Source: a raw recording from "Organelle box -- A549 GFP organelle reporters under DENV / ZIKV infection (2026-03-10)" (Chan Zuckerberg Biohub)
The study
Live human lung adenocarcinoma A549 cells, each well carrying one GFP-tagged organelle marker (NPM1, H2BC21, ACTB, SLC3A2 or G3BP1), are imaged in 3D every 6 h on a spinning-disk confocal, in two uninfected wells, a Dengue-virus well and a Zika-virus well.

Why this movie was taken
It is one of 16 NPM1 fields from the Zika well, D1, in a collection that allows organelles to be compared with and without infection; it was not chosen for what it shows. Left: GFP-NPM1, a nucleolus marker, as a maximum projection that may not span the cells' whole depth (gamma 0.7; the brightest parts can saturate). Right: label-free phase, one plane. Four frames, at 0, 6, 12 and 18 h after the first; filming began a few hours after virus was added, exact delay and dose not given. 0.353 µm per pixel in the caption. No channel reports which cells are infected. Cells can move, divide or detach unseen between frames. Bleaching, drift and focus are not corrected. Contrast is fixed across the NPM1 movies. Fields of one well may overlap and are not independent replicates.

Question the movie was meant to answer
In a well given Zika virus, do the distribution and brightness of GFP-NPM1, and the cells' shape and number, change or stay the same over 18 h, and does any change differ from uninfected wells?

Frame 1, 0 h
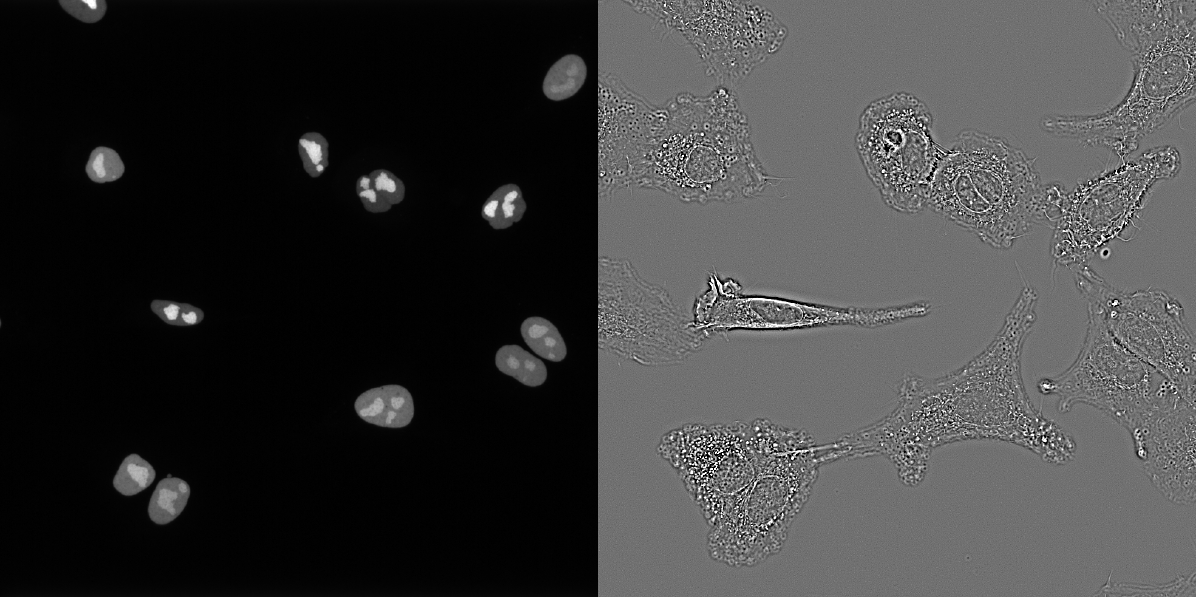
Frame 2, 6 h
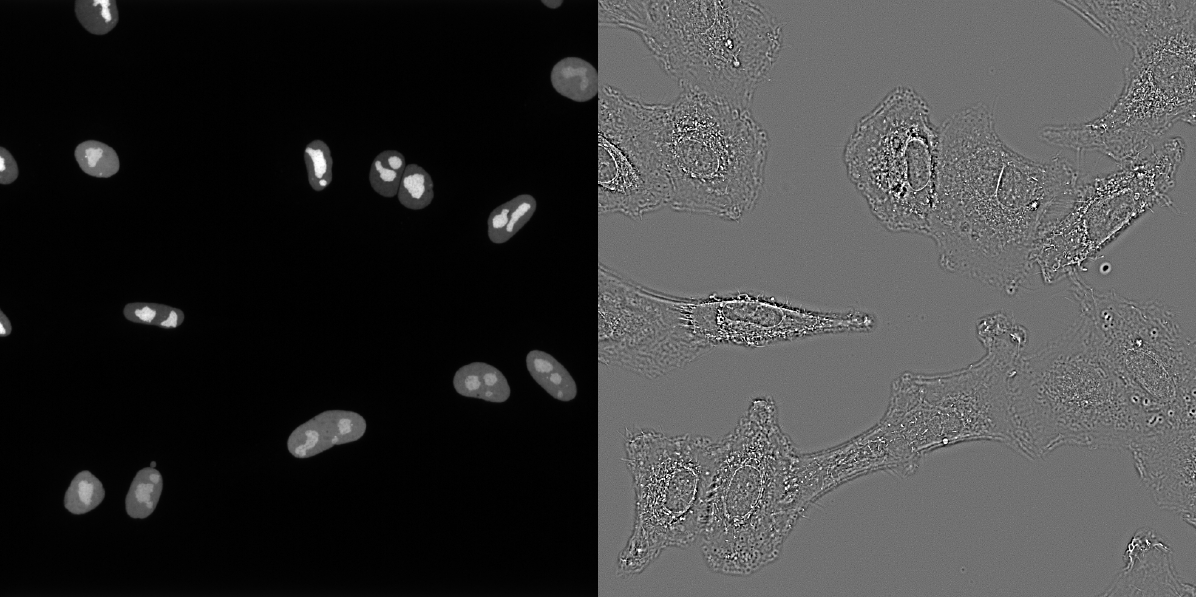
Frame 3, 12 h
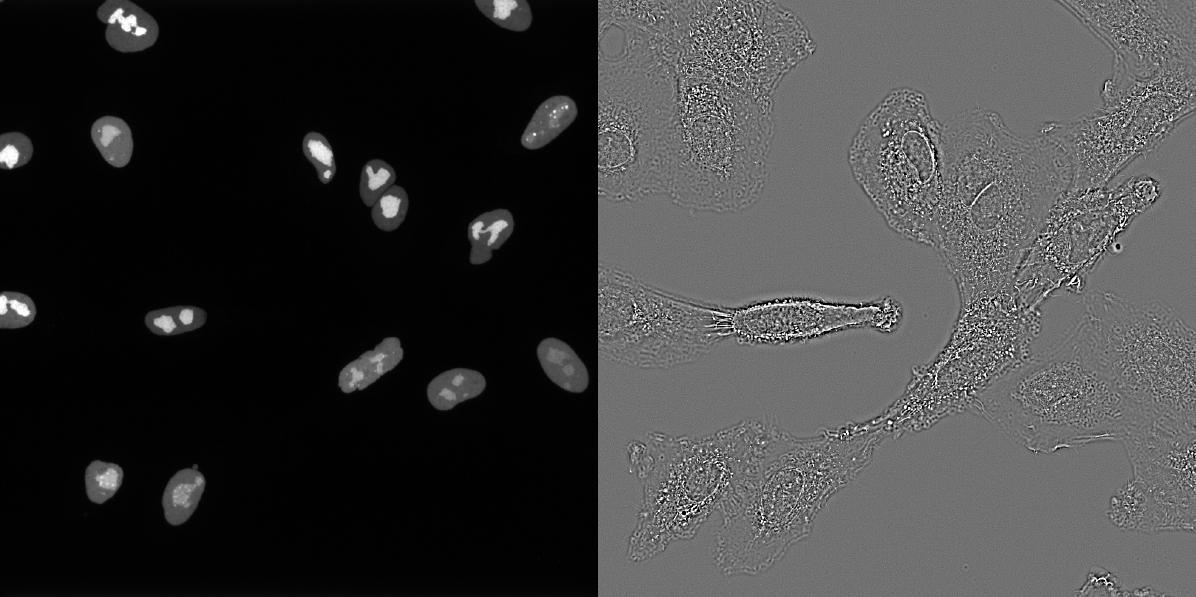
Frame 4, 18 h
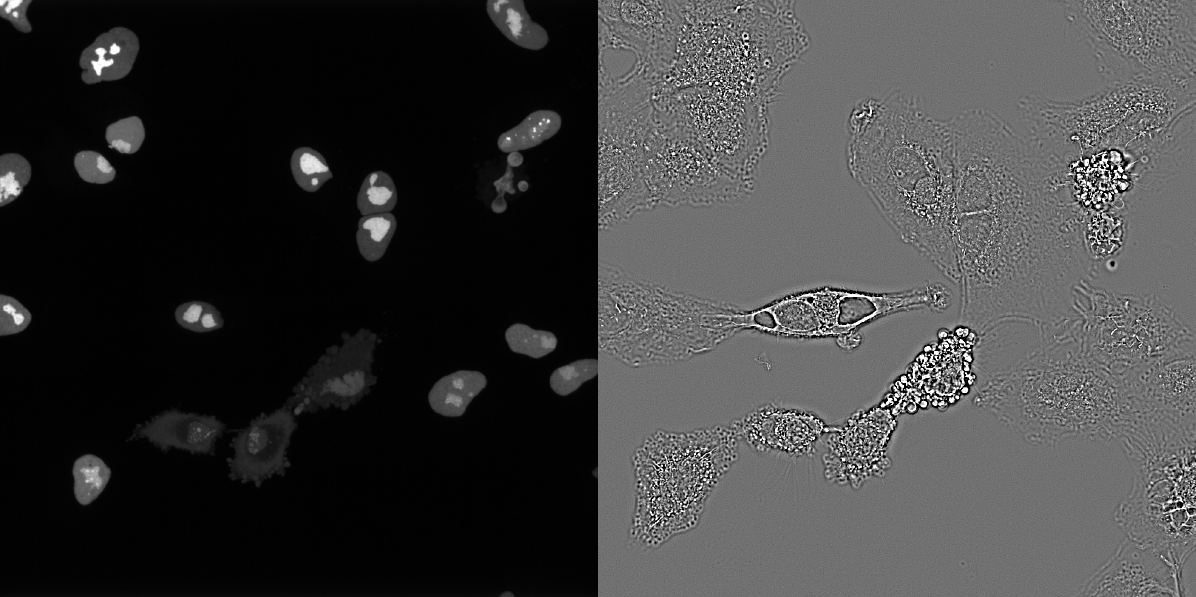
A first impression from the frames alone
Long-lived bright NPM1 foci on faint nucleoli in a spread cell. About a dozen bright NPM1 foci appear between 6 and 12 h and remain at 18 h on or near weak nucleoli, while the cell stays spread. The same protein gives both weak nucleoli and much brighter small condensates, so NPM1 may have entered a second dense phase inside or beside the granular component. Nucleolar stress, persistent prenucleolar-like bodies, protein aggregates, or NPM1 bound to a viral or basic protein such as capsid could do this. Persistence for at least two frames argues against a brief post-mitotic state, although individual foci cannot be followed.

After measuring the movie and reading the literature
Bright NPM1 specks in weak nucleoli, Zika well
In one Zika-virus well, three nuclei in two of three fields gathered the nucleolar protein NPM1 into many small bright specks over dim nucleoli between 6 and 12 hours of filming and kept them at 18 hours, with milder speckling in others; whether the virus caused it is untested.

The tests that would show cause are absent: no channel marks infected cells, there is one Zika well, and no stain or photobleaching was done. What follows is a pattern, with an inferred explanation.

NPM1 normally fills the granular outer part of the nucleolus. The nucleus picked out here was already weakly nucleolar, and smooth, at 0 and 6 h. At 12 h eleven bright foci of 1-3 pixels were detected, mostly over the dim nucleoli, and eleven again at 18 h, in a spread cell. Total nuclear GFP barely changed and one pixel per frame saturated. The nucleolar body did not fade as foci came. Matching single foci across 6 h did no better than chance, so only the state persists. The projection hides depth, so foci may lie beside the nucleolus.

The strong form was found in 3 nuclei, in 2 of 3 Zika fields and 0 of 3 others. The other two are an adjacent pair that went from compact, very bright nucleoli at 6 h to many foci on faint remnants at 12 h. A third Zika field shows milder speckling at 18 h. A relaxed detector gave 11 of 57 nucleus-frames in Zika at 12-18 h, about 8 nuclei, against 2 of 33 uninfected and 1 of 9 Dengue, and none in any well earlier. In a shuffled montage 17 of 17 positives among 70 were Zika, though I had seen the movies before.

Several measurements went the other way. At five or more foci the contrast is only 7 of 57 against 2 of 33. Those two uninfected nuclei were set aside by eye as recently divided, with strong nucleoli. One uninfected nucleus had a granular nucleolus and topped the first, discarded counter, which showed no Zika difference. A dying or multilobed Zika-well nucleus also carries foci.

Recent division does not fit the main nucleus, which stays single, or the pair, which had mature nucleoli first. Dying may follow: neighbours die by 18 h.

A Zika-related nucleolar stress state is the best reading, at 0.6, inferred. The nearest paper, PMC5709411, reports reduced nucleolar NPM1 in Zika-infected neural cells; PMC10723795 shows nucleolin droplets after CDK9 inhibition. Puncta of NPM1 in A549 cells within hours is what remains new, from limited searching. Capsid binding and a second dense phase remain untested. Scoring foci in virus-stained cells, with faster imaging to exclude division, in replicate wells, would settle it.

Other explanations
1. Spontaneous stress, well difference or reporter heterogeneity, unrelated to virus: 0.25. For: one Zika well; this nucleus was weak from 0 h; weak nucleoli exist in every well; one granular uninfected nucleus. Against: most uninfected weak nuclei stay smooth to 18 h.
2. Post-mitotic prenucleolar bodies: 0.07 for the main nucleus. For: divided cells in uninfected2_5 and ZIKV_6 do show many foci, and two uninfected ones passed my cytoplasmic-GFP cut. Against: one nucleus of similar area at 6, 12 and 18 h, no sister seen, foci at two times; the ZIKV_6 pair had compact nucleoli 6 h before foci. A division inside 6 h with the sister unseen is not strictly excluded.
3. Early or general dying: 0.06 as the whole explanation. For: neighbours die by 18 h; a dying or multilobed ZIKV_4 nucleus carries bright foci. Against: the main nucleus is intact and the cell spread for at least 6 h; fragmenting Dengue nuclei lack foci.
4. Saturation, focus, debris or projection: <0.03 for the foci existing; their depth relative to nucleoli stays open.
5. Kind of stress (CDK9/Pol II-type dispersal, proteotoxic aggregates, Pol I caps, NPM1-capsid droplets): cannot be separated by these data.

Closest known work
PMC5709411 (nearest; opened, passages read): Zika-infected rat and human neural progenitors and rat neurons. Nucleolar NPM1 immunostaining reduced (about 40% in rat NPCs), NPM1 territory smaller, in infected but not uninfected neighbour cells; overexpressed capsid does similar. Same: Zika, NPM1, weak nucleoli in non-apoptotic cells. Differs: fixed neural cells at days, averaged nucleolar signal, infection marked; puncta not described in the passages read. What is left as new: bright NPM1 puncta on weak nucleoli in live A549 cells within hours.
PMC10723795 (opened, passages read): drugs give distinct nucleolar stress states; CDK9 inhibition disperses nucleolin into small round droplets in live RPE1 cells within 2-3 h. Same: granular component lost, small droplets. Differs: drug, nucleolin, no virus.
PMC7168633 (opened, passages read): review; flavivirus capsids enter nucleoli, and JEV/DENV capsids bind B23 or nucleolin. Plausibility only.
Abstract only, not opened: PMC11326614 (flavivirus core nuclear import by importin-7); PMC4786410 (NPM1 phase separation with arginine-rich motifs); PMC12548426 and PMC5165206 (bunyavirus NSs and NPM1 or nucleolar disorganisation).

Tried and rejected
A first top-hat spot count scored corners of bright nucleoli, gave similar numbers in all wells and scored an uninfected nucleus highest (19); it showed no Zika difference and was replaced after seeing this. A ring-contrast count found the visible case and was kept; thresholds were then relaxed, so the criteria were chosen after the fact. Rigid matching of foci between 12 and 18 h did not beat random placement, perhaps because the nucleus bends. A sixth movie could not be opened. No p-value is given: nuclei repeat in time, fields may overlap, and Zika has one well.

